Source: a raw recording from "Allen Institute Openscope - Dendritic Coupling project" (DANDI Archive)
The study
The authors use a dual-beam two-photon mesoscope to image two depths of visual cortex at once in awake, head-fixed mice free to run on a wheel. Mice were habituated to Gabor sequences and natural movies, whose patterns were violated in later sessions.

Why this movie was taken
It is one of many recordings made to compare apical dendrites with cell bodies; this excerpt was not chosen for what it shows. Male mouse 661749 (Cux2-CreERT2;Camk2a-tTA;Ai93, 120 days), lateromedial visual area. GCaMP6f in layer 2/3 pyramidal neurons brightens as calcium rises with activity. Left: nominal 41 µm, aimed at apical dendrites (may include upper somata). Right: nominal 171 µm, aimed at cell bodies. A bright cell can ghost at the same spot in the other panel. Clips on screen: 'flower' reversed 0.7-9.7 s, 'flower' forward 10.7-19.7 s, 'worms' forward 20.7-29.7 s, 'Touch of Evil' forward 30.7-39.8 s, then reversed-then-forward 40.8-49.8 s; blank between. Running speed (cm/s, 2.5 s means): 41 55 59 18 48 0 20 55 22 0 2 51 20 25 25 7 39 9 37 59. Motion-corrected and denoised; three 9.5 Hz frames averaged per frame (about 0.3 s); 160 frames, 0-50.12 s. Contrast fixed, set separately per panel; scale not recorded; may be rotated or mirrored.

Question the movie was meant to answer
Does coupling between apical dendrites and somata depend on how well visual input matches predictions?

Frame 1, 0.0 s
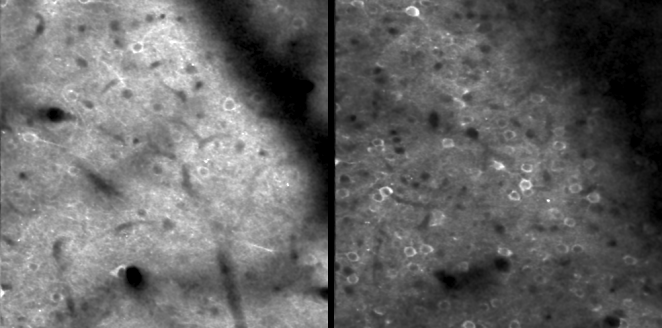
Layer 2/3 pyramidal neurons of the lateromedial visual area are being sampled at two levels. Their cell bodies integrate input and fire, while their apical tufts, near the pia, are known from other work to receive much of the feedback from higher areas. Somatic spikes can back-propagate into the tufts, and strong dendritic input can drive calcium events that promote firing. The experiment asks whether this coupling changes when a familiar movie is violated, for example by being reversed.

In the shallow plane, GCaMP6f fills a dense felt of fine processes, probably mostly dendrites and axons, with one straight neurite segment and a few ring-shaped upper somata. The deeper plane holds many somata, ringed because the sensor is largely excluded from the nucleus. Blood vessels lack sensor and appear as dark tubes and spots; a large one, probably at the pial surface, borders the shallow tissue and likely shades the deeper tissue beneath it.

The screen is still blank, 0.7 s before the reversed flower clip, and the mouse is running fast, which in mouse visual cortex often raises excitability. A few deep somata outshine their neighbours, including one almost filled in, but a single frame cannot separate recent spiking from high expression, so this is only the starting reference.

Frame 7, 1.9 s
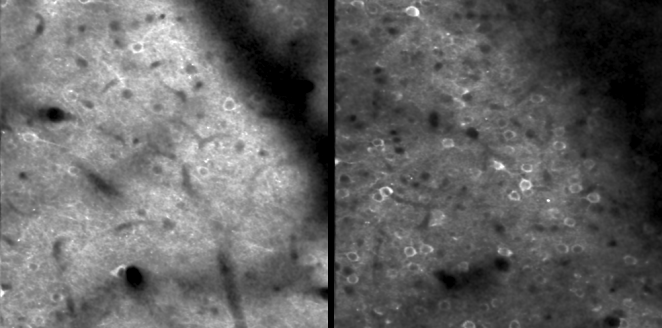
The straight neurite in the shallow plane is clearing calcium. Its whole visible length fades steadily and is faint by 1.9 s, which fits GCaMP6f decaying after an event at or before the start of the excerpt. Its earlier prominence was therefore largely activity rather than high expression. A bright punctum in the nearby felt fades faster, within about 0.6 s, so it probably belongs to a different process or a small compartment such as a spine or bouton.

In the deeper plane, two separate small structures flare together. A compact bright structure, probably a small or clipped soma, and a distant knot of puncta both rise by 0.3 s and peak near 0.6 s; the first is back to its resting level by 1.3 s, while the knot fades over about a second. Neighbouring somata barely change. Both began while the screen was still blank, so the clip that started at 0.7 s did not trigger them, although the blank itself could have.

Over the clip's first 1.2 s, no broad somatic or tuft response appears, despite fast running. Any early response is probably sparse or too weak to see here. The filled deep soma stays bright, hinting at a high baseline or sustained calcium.

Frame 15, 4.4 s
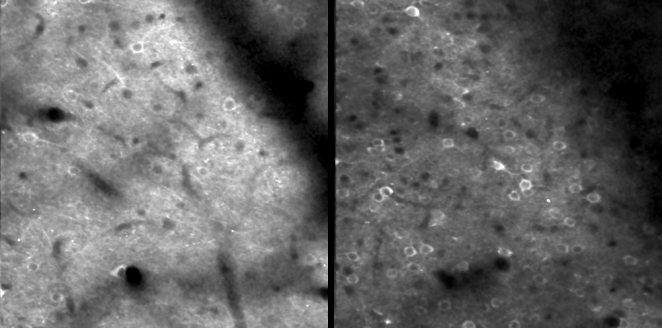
A single deep neuron, probably a pyramidal cell, fires a brief burst about 1.5 s into the reversed flower clip. Close to the filled soma noted earlier, a compact, soma-sized spot jumps from almost nothing at 1.9 s to very bright by 2.2 s, stays bright at 2.8 s, dims by 3.2 s and is nearly gone by 3.5 s. A fast rise and roughly one-second decay fit calcium entering with a few closely spaced spikes, then being cleared. Its near-invisibility beforehand shows how dim GCaMP6f can be in a quiet cell.

At 4.4 s another small spot lights up near the far edge of the deep plane, too recently to tell soma from dendrite.

Neighbouring somata hold steady and no matching tuft flash appears in the shallow plane. The burst may not have produced detectable tuft calcium, or the tuft may lie outside that plane. One burst during fast running cannot be tied to the reversal.

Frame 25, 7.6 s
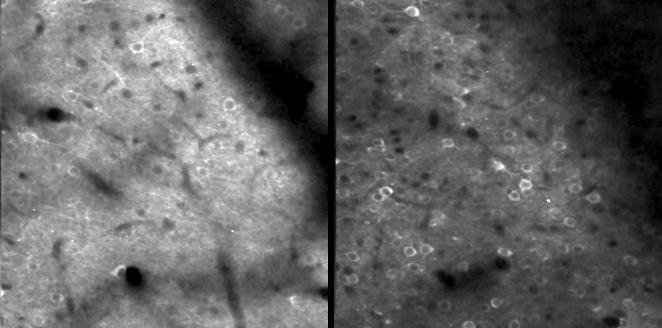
Deep pyramidal neurons keep firing one at a time as the reversed flower clip runs, with no population-wide response. The strongest event is in an irregular, filled soma with a process reaching toward neighbouring ringed cells. Soma and process brighten together between 4.4 and 5.0 s, then fade to near their starting level by about 6.6 s. That fits a spike burst with calcium entering both compartments, although frames this slow cannot show which led. Its bright baseline probably reflects high resting calcium or sensor level, but the cell is clearly still responsive.

The spot near the deep plane's edge grows to soma size, so it is probably a cell body; it peaks at 4.7 s and has largely cleared by 6 s. Another soma flashes near 5.4 s, and one more fires around 6.6-6.9 s, fading to a ring by 7.6 s.

In the shallow plane, a small branched process lights up by 7.6 s with no flash at the same spot below, so a ghost is unlikely. Nothing visible links it to any of these somata. Running stayed fast until about 7.5 s, so reversal and locomotion remain inseparable.

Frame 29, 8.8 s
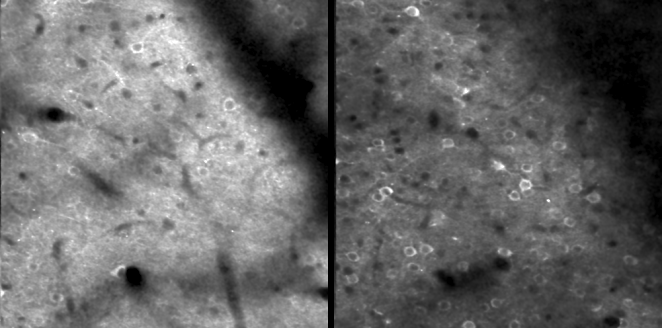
The small branched process in the shallow plane has finished a short, local calcium event. It was bright at 7.6 s, faded sharply by about 7.9 s and is lost in the felt by 8.8 s, without recruiting the surrounding neuropil. As it fades, a second short process far from it lights at 8.2-8.5 s and dims by 8.8 s. Either could be a dendritic branch or an axon, since GCaMP6f fills both, and no deep soma can be paired with them.

In the deep plane, a compact bright patch beside a small vessel strengthens from 8.5 s and peaks at 8.8 s. It is not the filled soma at the upper margin, which stays level. A small elongated spot above the large dark vessel, faintly visible throughout, begins to brighten only at 8.8 s. Its size suggests a dendrite or a cell clipped by the plane, rather than a whole soma. The soma that fired near 6.9 s stays a dim ring.

Mean running speed has fallen from 59 to 18 cm/s, yet the somata and felt show no obvious shared dimming. Activity therefore remains sparse, with no detectable population response to the reversed clip or to slowing.

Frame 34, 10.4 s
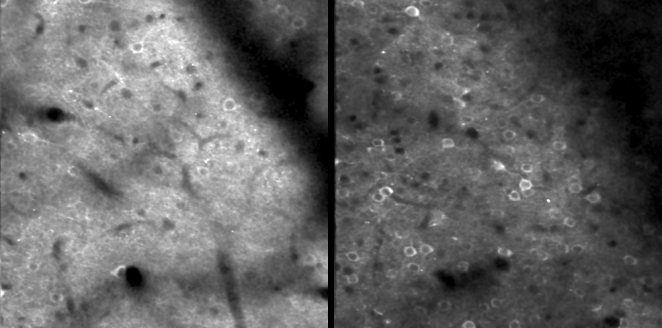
Three small deep structures, none of them touching, raise calcium within the same third of a second, just before the reversed clip ends at 9.7 s. At 9.1 s a previously faint soma fills with signal, a pair of tiny puncta appears across the tissue from it, and the elongated spot above the vessel, which had begun to brighten at 8.8 s, reaches its peak. The soma and spot are already fading at 9.5 s, the puncta slightly later, and all are nearly gone by 9.8 s. The soma clears faster than the burst near 2.2 s, so it probably fired fewer spikes. Shared input could align these events, but one coincidence may be chance.

Because they precede the blank screen, they are not responses to its onset. During the blank, a deep punctum and part of a ringed soma light at about 10.1 s; they are too isolated to call an offset response. The compact patch beside the small vessel has dimmed.

The shallow plane has brief local events over the same second: a punctum at 9.1-9.5 s, a compact patch at 9.5-9.8 s and a faint, straight process near that patch by 10.1 s. The process could be a dendrite or an axon. These follow one another rather than flash together, and none lies at the spot of the deep soma, so they are not its ghost and coupling remains untested here.

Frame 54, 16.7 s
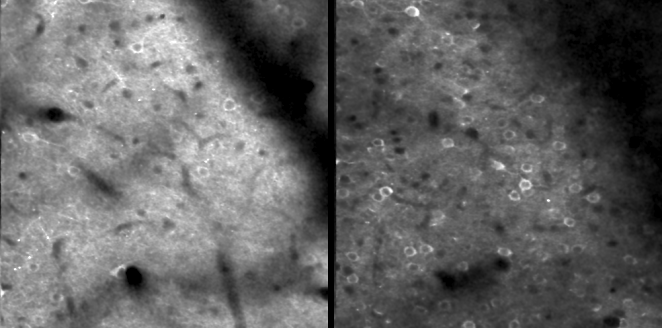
Deep neurons fire in a series of small, separate events across the forward flower clip, some of them coincident, while most somata stay level. As the blank gives way to the clip, several thin processes along one edge of the deep plane brighten together, peaking at 11.0 s and fading by 11.7 s. They fan out as if from a cell body just outside the field, so they are probably dendrites of one neuron, though axon branches are possible. The knot of puncta that flared at 0.6 s lights with them, and another small structure from 0.6 s brightens weakly at 10.4 s, before the clip.

Single somata follow. The edge cell that fired near 4.7 s peaks again at 12.0 s. The upper of two abutting ringed cells fills at 12.6 s and is back to a faint ring by about 13.2 s, its touching partner staying at baseline. The cell that burst near 2.5 s fires again at 15.4 s. At 16.1-16.4 s four well-separated deep structures, at least two of them somata, light within one frame of each other, which suggests shared input more than any single event does, though chance remains possible.

A cluster of shallow puncta and thin strands begins to light at 16.4 s and is clear by 16.7 s. Beads along fine lines suggest axonal boutons, though spines are possible; they lie away from the active deep somata. Mean running speed fell from 48 to 0 cm/s near 12.5 s without clear shared dimming.

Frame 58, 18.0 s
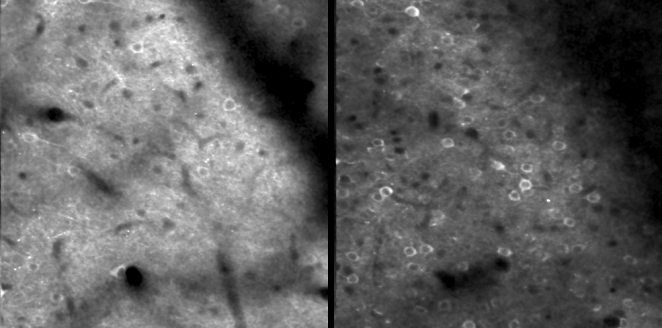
Activity in the shallow plane passes from one fine process to another while the deep somata stay quiet. The thin strand that was lit at 16.7 s loses its calcium signal by about 17.3 s. At 17.7 s a short, knobbly segment lights up beside the same bright punctum, running in a different direction, and it is stronger at 18.0 s. A spike should invade connected axon branches within milliseconds, so this staggered timing weakens my earlier idea of boutons active together on one axon. More likely these are two neurons' processes crossing, or dendritic branches activated separately. The knobs could be spines or boutons. Several nearby puncta persist, so some of them may simply hold more sensor.

No deep soma flashes with the new segment, and nothing brightens beneath it, so neither a visible parent cell nor a ghost explains it. As mean running speed rises from 20 to 55 cm/s around 17.5 s, the resting tissue in both planes begins to dim together, by 2-3% by 18.0 s. A change shared so closely by two depths could be less neuropil activity, more blood in the overlying vessels or a slight shift of the brain, so it cannot be credited to the neurons.

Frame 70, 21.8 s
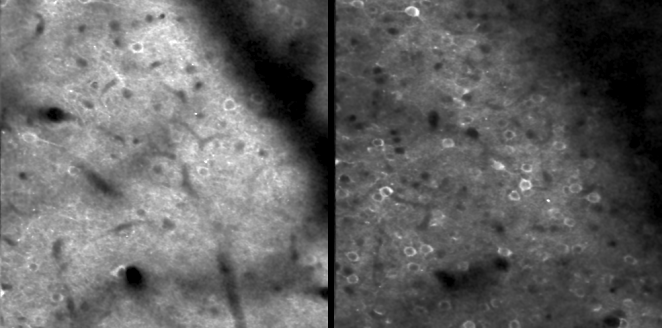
The shallow process cluster is clearing its calcium while no deep soma fires strongly across the end of the forward flower clip, the blank and the start of 'worms'. The knobbly segment and most of the nearby puncta fade over the next second or two and are largely lost in the felt by 21.8 s. I suggested that some of those puncta simply held more sensor, but their fading points more to activity, though a slight change in focal depth could contribute because a few rings in both planes also change clarity.

Elsewhere in the shallow plane, a single punctum brightens by 18.6-19.2 s and remains bright at 21.8 s, without a matching spot below. This outlasts the roughly one-second somatic bursts, so it probably reflects repeated activity in a bouton or spine, or a bright structure moving into focus.

In the deep plane, weaker events recur around the blank. Part of the fan of edge processes seen at 11.0 s lights again near 19.2 s and at 20.5 s, and the compact structure that flared at 0.6 s brightens slightly at 20.5-20.8 s. Both rise before 'worms' starts at 20.7 s, so its content did not drive them. No broad response follows as mean running speed falls from 55 to 22 cm/s and the tissue recovers only a few per cent of brightness. Without a strong somatic event, this interval cannot test coupling.

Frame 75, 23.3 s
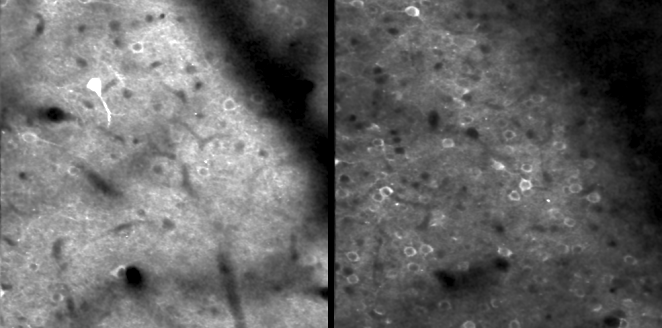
A shallow-plane neuron fires the strongest event so far, loading its soma and attached dendrite with calcium about 2 s into 'worms'. At 21.8 s the cell was barely visible; a faint ring and a punctum along its process appear by 22.7 s, soma and process are clearly lit by 23.0 s, and by 23.3 s the soma is filled and a fine side branch shows. This stepwise climb suggests spiking continued for several hundred milliseconds. Back-propagating spikes could load the dendrite, but dendritic input could contribute; the frames are too slow to tell which led. It is probably an upper layer 2 pyramidal cell with an obliquely running dendrite.

In the deep plane only a very faint copy appears at the same spot, most likely a crosstalk ghost rather than a second cell. A different deep soma stirs at 22.1 s, flashes at 22.7 s and is fading by 23.3 s, and a separate punctum lights from 22.4 s and is also fading by 23.3 s. Neighbouring neurons stay quiet. Mean running speed falls to 0 cm/s from 22.5 s, so neither clip nor stopping can be identified as the trigger.

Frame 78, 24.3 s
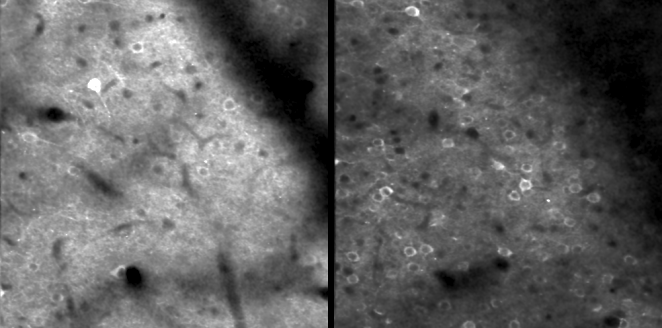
The shallow neuron's burst is ending, and its dendrite clears calcium visibly before its soma. The fine side branch is fading by 23.6 s and lost by 24.0 s. The main process dims along its whole length, leaving a thin thread with a few beads by 24.3 s, while the soma is still filled and only starting to lose brightness at its lower edge. Thin processes have more membrane per volume, so pumps and exchangers can empty them faster than a cell body. Part of the difference may be display saturation, which would hide early decay in the soma. The remaining beads are probably spines or thicker stretches of dendrite holding more sensor.

Because both compartments took part, this is the clearest soma-dendrite pairing so far, but within one plane and close to the soma, so it does not test coupling to the distal tuft.

The deep punctum that lit near 22.7 s has cleared by about 24.0 s, so it was a brief event in a bouton, spine or clipped process. Neighbouring somata hold steady, and nothing answers 'worms' broadly while the mouse stands still.

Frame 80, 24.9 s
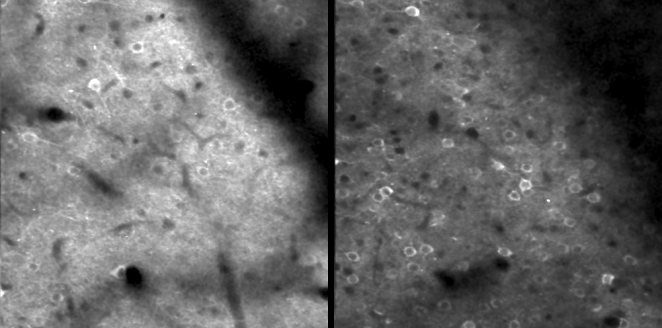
A deep pyramidal neuron near the tissue margin fires about 4 s into 'worms', just as the shallow neuron's burst runs down. Its faint ring brightens sharply between 24.3 and 24.6 s and is brightest at 24.9 s. The abrupt rise fits a few closely spaced spikes, and the short corners on its outline are probably the bases of dendrites. Its nucleus stays darker than the rim, so the signal is mainly cytoplasmic. Nearby somata stay level, and nothing brightens at the same spot in the shallow plane, though its tuft need not lie directly above.

The shallow soma now clears too, dimming by 24.6 s and regaining a ring by 24.9 s, while its dendrite is down to faint traces. This supports slower clearance in the soma than in the thin process, although saturation may still exaggerate the lag.

The mouse is still stationary, so this deep burst does not need running.

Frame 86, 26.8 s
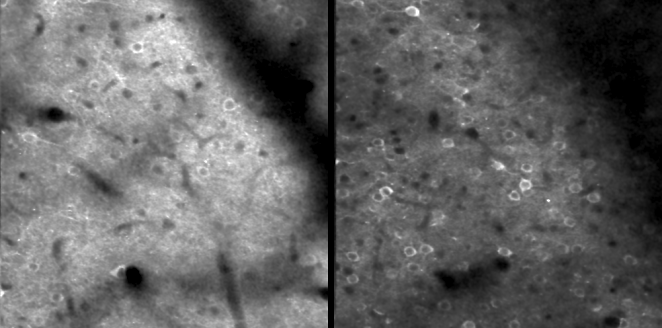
The shallow neuron has finished clearing its burst and the network is back to its sparse resting state. Its soma still outshines its surroundings at 25.2 s, is a modest ring by 25.8 s and is close to its faint pre-burst level by 26.2-26.8 s. From the filled state at 24.3 s, recovery took nearly 2 s, long after the side branch had gone. This fits a large somatic calcium load from prolonged spiking, slowly extruded or buffered.

The deep margin neuron clears faster: bright at 24.9 s, it has lost more than half of its signal by 25.2 s and nearly all by 25.5 s. Such a quick loss fits a small load from a few spikes.

Near the upper end of the deep plane, two small structures brighten weakly at 26.5-26.8 s, too faint and partial to identify as somata. No strong somatic or tuft event is evident as 'worms' continues and the mouse barely moves.

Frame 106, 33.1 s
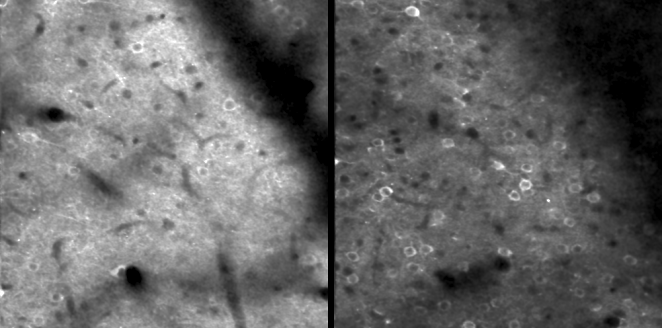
Deep pyramidal neurons resume firing individually as mean running speed jumps from 2 to 51 cm/s from 27.5 s. A soma-sized structure high in the deep plane, which also fired at 16.1 s, starts to rise at 27.4 s, is intensely bright at 27.7 s and has mostly cleared by 28.4 s, which fits a short burst.

The bright cell with processes at the upper margin, the filled soma noted at the start, then fires twice. It first brightens at 28.1-28.7 s, clears partly by 29.3 s, then fills to its brightest at 29.6-29.9 s and shows a darker centre again by 30.9 s. Its second rise also precedes or meets the end of 'worms' at 29.7 s, so the blank did not start this activity. Arousal from running could favour it, but most neighbours stay level.

A small deep soma lights at 29.6-29.9 s and is gone by 30.6 s. During the blank that follows, the compact structure that flared at 0.6 s brightens again, from 30.3 s to a peak at 30.6 s, as it did weakly in the two previous blanks; the knot of puncta joins at 31.2 s. This repetition makes a response to the change of screen plausible in these few structures. 'Touch of Evil' evokes no broad response by 33.1 s, and the only shallow events are brief isolated spots.

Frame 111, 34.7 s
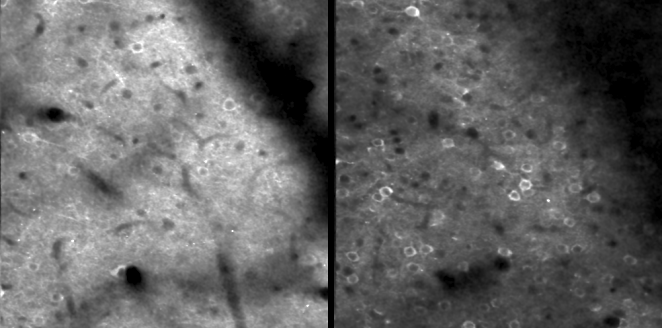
Three deep pyramidal neurons fire almost together about 2.5 s into 'Touch of Evil', while most of the layer stays quiet. One sits beside the bright ringed cell near the irregular soma: it brightens at 33.4 s, peaks at 33.7 s around a still-dark nucleus, dims by 34.0 s and is near its resting ring by 34.4 s. This fits a few closely spaced spikes loading the cytoplasm. Its immediate neighbour holds steady, so the drive is cell-specific.

The second is the margin neuron that fired at 24.9 s; it also lights from 33.4 to 33.7 s but is nearly gone by 34.0 s, suggesting a smaller load. The third, the edge cell active at 4.7 and 12.0 s, peaks slightly earlier, at 33.4 s, and is gone by 34.0 s. Shared input from the clip could align them, but one coincidence may be chance, and mean running speed stays near 25 cm/s.

In the shallow plane a tiny punctum appears at 34.4 s and persists at 34.7 s, probably a bouton or spine. It follows the somatic onsets by about a second, too late for direct back-propagation from these bursts, and no tuft event accompanies them.

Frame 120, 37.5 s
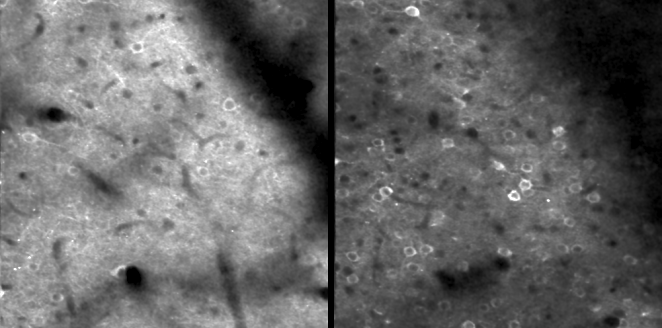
Deep pyramidal neurons continue to fire individually as "Touch of Evil" plays, and none of them draws in its neighbours. The bright cell at the upper margin bursts again. It fills with calcium at 35.9 s and is mostly cleared by 36.6 s, more briefly than near 29.9 s, probably because it fired fewer spikes.

By 37.2 s two more somata are active. A bright ringed cell near the irregular soma peaks then and is already dimming slightly at 37.5 s. Farther toward the dark vessel, a previously faint cell brightens across its soma and is stronger still at 37.5 s, suggesting continued or later spiking. The soma touching it stays at rest, so its activation is cell-specific.

In the shallow plane, aligned puncta appear by 36.6 s and extend into a row by 37.5 s. They are probably boutons on an active axon, though dendritic spines are possible. They precede the 37.2 s somatic events and have no matching spots below. Mean running speed stays near 25 cm/s, so no speed change in these averages explains the bursts.

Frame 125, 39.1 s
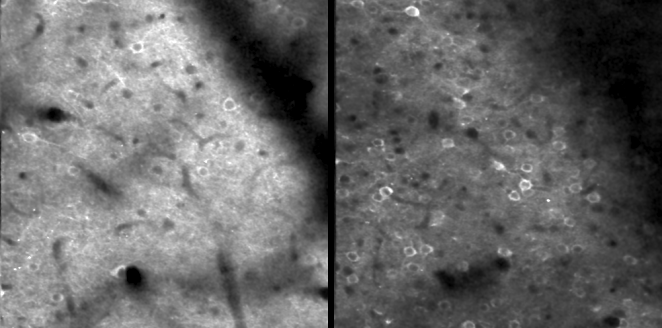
Both deep pyramidal neurons that were active at 37.5 s stop spiking and clear their calcium, returning the layer to its sparse resting state before "Touch of Evil" ends. The cell touching the dark-shaded margin falls to well under half of its peak by 37.8 s and to a faint ring by 38.1 s. That quick loss points to a small load from a few spikes rather than the sustained firing I considered. The ringed cell near the irregular soma is clearly down at 37.8 s and close to a steady ring from 38.1 s, which fits a similar short burst from a brighter baseline. The bright ring beside it stays level relative to the tissue, probably because it holds more sensor or has a higher resting calcium.

Two other deep structures rise at 37.5 s, peak at 37.8 s and fade by about 38.5 s: a soma-sized spot at the far edge and the punctum that lit near 22.7 s. The shallow row of puncta is brightest at 38.1 s and still visible at 39.1 s, outlasting the somatic transients, so repeated axonal activity is likelier than tuft calcium driven by these cells.

As mean running speed falls from 25 to 7 cm/s from 37.5 s, resting tissue in both planes brightens together by 5-6% within about 0.6 s. It could be shared neuropil activity, a blood-volume change or a slight brain shift; it is not a set of somatic bursts.

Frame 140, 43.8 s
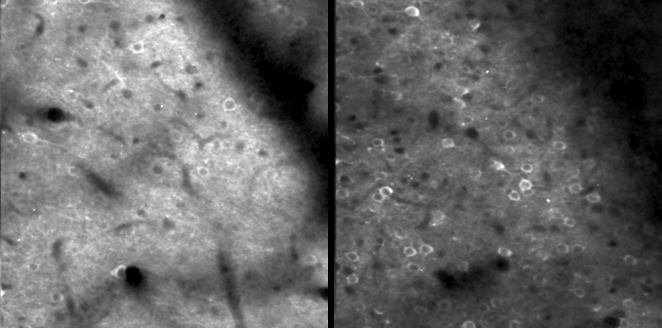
Deep pyramidal neurons keep firing singly across the end of "Touch of Evil", the blank and the start of its reversed version. At 39.7 s a small soma beside a row of dark vessels flashes, back to a faint ring by 40.7 s. A cell higher in the layer also brightens at 39.7 s, is completely filled by 40.3-40.7 s and is near baseline by 42.2 s. It is the compact structure that brightened at 0.6, 10.4, 20.8 and 30.6 s, so it has now been active in or beside every blank, this time most strongly. Here its rise begins slightly before the blank at 39.8 s, so the blank cannot be the whole cause, though it may add to the spiking.

The knot of deep puncta, probably boutons or spines, rises from 40.3 s, peaks at 41.0 s and is almost gone by 43.8 s; it too has lit near most earlier transitions. The fanned edge processes flash together again at 41.0 s. All of these precede or meet the start of the reversed clip, at both forward and reversed transitions, so they do not signal reversal. About 2 s into the clip, the soma that fired at 27.7 s fills at 42.6-42.9 s, then largely clears by 43.8 s; its neighbours stay quiet.

In the shallow plane the branched process active at 7.6 s lights again at 41.9 s, with no matching spot below or obvious partner soma. The row of puncta has faded, favouring past activity over high sensor content. Neither the reversal nor running, rising to 39 then falling to 9 cm/s, evokes a broad response.

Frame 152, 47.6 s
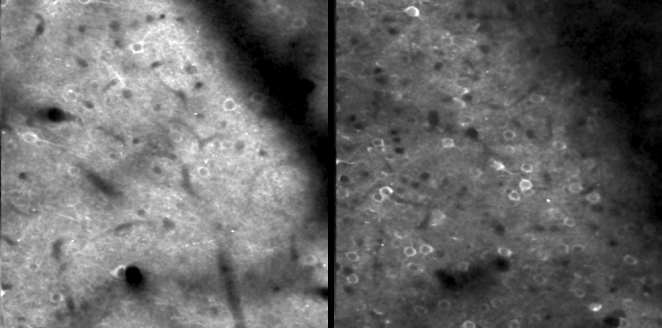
Fine processes at the edge of the deep plane now give their strongest shared event, as running resumes (mean 9 to 37 cm/s from 45 s). At 45.1-45.4 s a deep pyramidal soma near the tissue edge brightens; it is much dimmer by 45.7 s and near its resting ring by 46.3 s, which fits a short burst. Then, at 46.3-46.6 s, the fanned thin processes and puncta along that edge light together and largely fade by 47.0 s. The same set lit at 11.0 s, weakly near 20.5 s and at 41.0 s, rising and falling in step each time. They point back toward a common origin outside the field, so they are probably dendrites of one unseen neuron, with axon branches or shared input less likely. The burst soma is well separated, stayed quiet in their earlier events and shows no link to them. A lone deep punctum peaks at 46.3 s and fades more slowly.

In the shallow plane, beads along a thin line emerge by about 46 s and form a clear row by 46.6-47.6 s, probably an active axon, though a spiny dendrite remains possible. Another deep soma is filled at 47.6 s. If the clip turns forward midway, near 45.3 s, that change overlaps the running increase, so neither can be credited. Most somata stay level.

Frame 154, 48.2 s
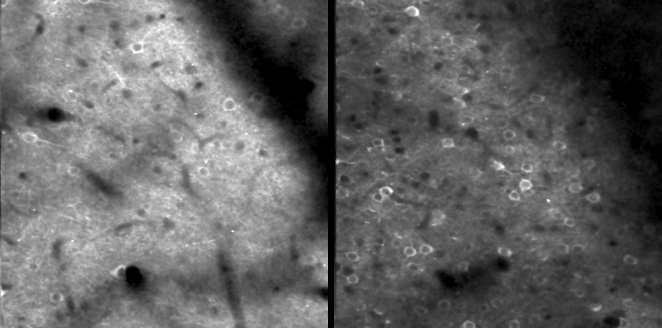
The deep soma that was filled at 47.6 s ends its burst and clears most of its calcium. It is still at its peak at 47.9 s, then loses about two thirds of its signal by 48.2 s, leaving a faint partial rim. Such quick clearance fits a small load from a few spikes, like the shorter bursts seen earlier, and its neighbours never joined in.

The row of shallow beads stays lit throughout and so outlasts this somatic transient. Sustained axonal activity remains the likelier explanation, although repeated activity in a spiny dendrite is still possible. The lone deep punctum, by contrast, has almost returned to baseline by 48.2 s, about 2 s after its peak, as expected for one short event.

As mean running speed rises from 37 to 59 cm/s from 47.5 s, the resting tissue in both planes dims together by about 7-8% between 47.6 and 48.2 s. This matches the direction seen near 17.5 s and is opposite to the slowdown at 37.5 s. Vessel dilation alone may be too weak, since activity-independent GFP in layer 2/3 of mouse V1 changed by only about 1% at locomotion onset, and upward (PMC12119086); a slight brain shift or a fall in neuropil activity could contribute. No tuft event accompanies the burst to test coupling.

